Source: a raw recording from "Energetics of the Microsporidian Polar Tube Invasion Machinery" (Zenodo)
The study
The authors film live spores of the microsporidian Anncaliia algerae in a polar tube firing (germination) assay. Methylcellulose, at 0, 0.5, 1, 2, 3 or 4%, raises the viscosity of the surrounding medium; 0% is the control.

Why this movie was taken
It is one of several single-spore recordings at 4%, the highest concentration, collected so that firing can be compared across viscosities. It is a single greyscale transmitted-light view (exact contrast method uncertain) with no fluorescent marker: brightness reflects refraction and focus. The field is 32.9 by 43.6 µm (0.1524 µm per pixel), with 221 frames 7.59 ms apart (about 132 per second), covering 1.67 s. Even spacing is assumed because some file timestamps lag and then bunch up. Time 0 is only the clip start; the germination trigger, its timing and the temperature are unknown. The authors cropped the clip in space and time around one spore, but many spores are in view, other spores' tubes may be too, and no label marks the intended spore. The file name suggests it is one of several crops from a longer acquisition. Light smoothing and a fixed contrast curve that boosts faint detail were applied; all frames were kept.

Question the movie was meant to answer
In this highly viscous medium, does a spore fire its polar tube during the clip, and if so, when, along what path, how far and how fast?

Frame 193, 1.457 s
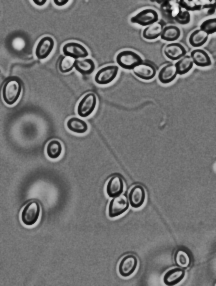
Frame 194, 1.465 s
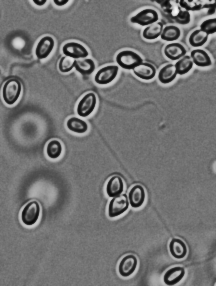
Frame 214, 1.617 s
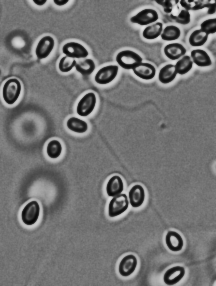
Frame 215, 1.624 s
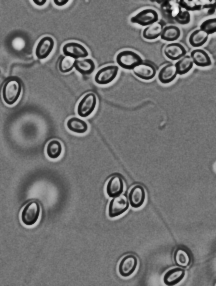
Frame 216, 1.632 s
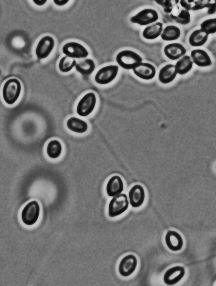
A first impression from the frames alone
The emptied tube hauls its own spore by about 4 µm, and the pull begins while the droplet is still filling. Seen: the spore creeps toward the tube from about 1.39 s, jumps with the thinning, then glides at up to about 30 µm/s and later 6-10 µm/s (after reordering frames) while neighbours hold position. The movement is about 10% of the exposed tube length. Inference: the likeliest cause is elastic axial recoil of a wall stretched by pressure and cargo. The visible stretch shortening as the spore approaches a fixed group is only geometry, so the tube could equally be sliding past that group, taking up slack, or being drawn back into the spore. Early onset means tension is not purely a consequence of complete emptying. In thick medium the tube may be held well enough to make the spore the moving end.

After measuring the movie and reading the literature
Emptied polar tube drags its own spore forward
In two filmed microsporidian spores in thick medium, the empty spore moved several micrometres along its own tube just as the cargo finished leaving, as if the emptied tube were pulling it; the cause of the pull was not tested.

What could not be tested comes first. No marks exist on the emptied tube, so elastic recoil cannot be told from tube being drawn back into the spore. Tube lengths are single hand tracings of a two-dimensional projection. Only three opened clips show a tube emptying, so nothing can be said about viscosity.

A microsporidian spore infects by firing a long tube and squeezing its contents through it. In this clip the lower-right spore fires, a droplet forms at upper left, and then the spore itself travels along its tube. The clip's last frames are out of order: whole-frame matching puts 215 and 217-221 after 193. The jump at frame 194 and the return at 215 are splices, and some frames seem to be missing before 194. In repaired order the spore moves 3.85 um, other spores at most about 0.36 um. The creep reported from 1.39 s is within drift; clear motion starts at 1.43 s.

The droplet reaches its final size at frames 191-192. The spore has then moved well under 1 um, so the pull does start before filling ends, but most of the travel follows. Tube bends flatten and the tube cuts a corner near the upper spores. The spore-to-hook distance falls 3.3 um, more than the 1.1 um of visible slack, assuming the hook stayed put.

The same thing happens in the one other opened 4% clip that empties: the spore moves at least 9.4 um, while one reference spore shifts 0.9 um and the other 0.4 um; traced length falls 19% with the hook near the same place. There the motion begins before the tube visibly thins below its starting contrast. In a 0% clip the tube goes taut, but the spore moves only 1.6 um against earlier wandering of 0.6 um and reference motion of 0.75 um, and the tube is wavy again at the end: weak. In three clips without thinning the spore stays within 0.37 um; one shows a faint body at the tip, so cargo delivery without a pull cannot be ruled out.

Hauling is thus seen in 2 of 2 emptied 4% events. Shortening after delivery is known: 3% in A. algerae, 24% in E. hellem (PMC7526891), and a stretch-and-contract wall has been proposed (PMC10931468). The source paper's searched passages do not mention it. What remains new is the spore as the moving end and the larger apparent shortening.

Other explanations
1) Tube drawn back into the spore (about 30%): looks identical without marks; not excluded. By analogy only, E. hellem shortening was described as distributed rather than retraction (PMC7526891).
2) Slack take-up at constant length (about 5%): visible slack was only about 1.1 um in this clip and 1.4 um in 4% spore 8, and chords fell 3.3 and 9.6 um. This relies on hand tracing and a common distal point.
3) Whole tube sliding distally (about 7%): in 4% spore 8 the hook and droplet stay near the same place; in the main clip the droplet brightness stays at the same pixels. Tube piling up out of focus in the hook is not excluded.
4) Stage drift, flow or focus (about 2%): other spores do not follow. Focus changes through the main clip; in 4% spore 8 the images show little focus change. Tilt or movement in depth was not measured, so contours are two-dimensional projections.
5) Frame disorder (<1%): fakes the jump and the return, not the displacement; 4% spore 8 shows no disorder.
6) Release from adhesion to the partner sets the onset: compatible with pulling, not tested.

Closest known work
Nearest: PMC7526891 (opened by passages). Polar tubes shorten after cargo emergence, 24% in E. hellem, 3% in A. algerae and 5% in E. intestinalis at 3 s; distributed along the tube in E. hellem; an earlier report in A. algerae is cited. Same: post-delivery shortening in this species. Left as new: in 2 events the spore end is hauled, with hand-traced shortening of 11% and 19% within under a second, in 4% methylcellulose. The passages read do not mention spore hauling; the full text and videos were not checked.
PMC10931468 (opened by passages): V. necatrix tube shortens after cargo emergence; wall proposed to stretch and contract, with 'mechanical recoil'. Same proposed mechanism; no spore displacement in passages read.
PMC10468886 (opened): review, rapid shortening once the sporoplasm is released.
PMC10381864 and PMC7040029 (opened by passages): PTP1 elasticity only.
The older Frixione work was not reachable.

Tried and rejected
The first tracking script gave no output; the focus-gap script stopped part-way, leaving numbers for one region. First droplet window in the main clip was misplaced, replaced in a check. Early tracks in a check for touching or defocusing spores are unreliable (partner alternates by about 1 um; one reference drifts 1.4 um with focus) and unused. Creep at 1.39 s rejected. Speed across 221->194 discarded. Automated ridge tracing of the tube was not done; contours are hand polylines. No marks usable for strain. Viscosity dependence not testable: one 0% and two 4% clips emptied.

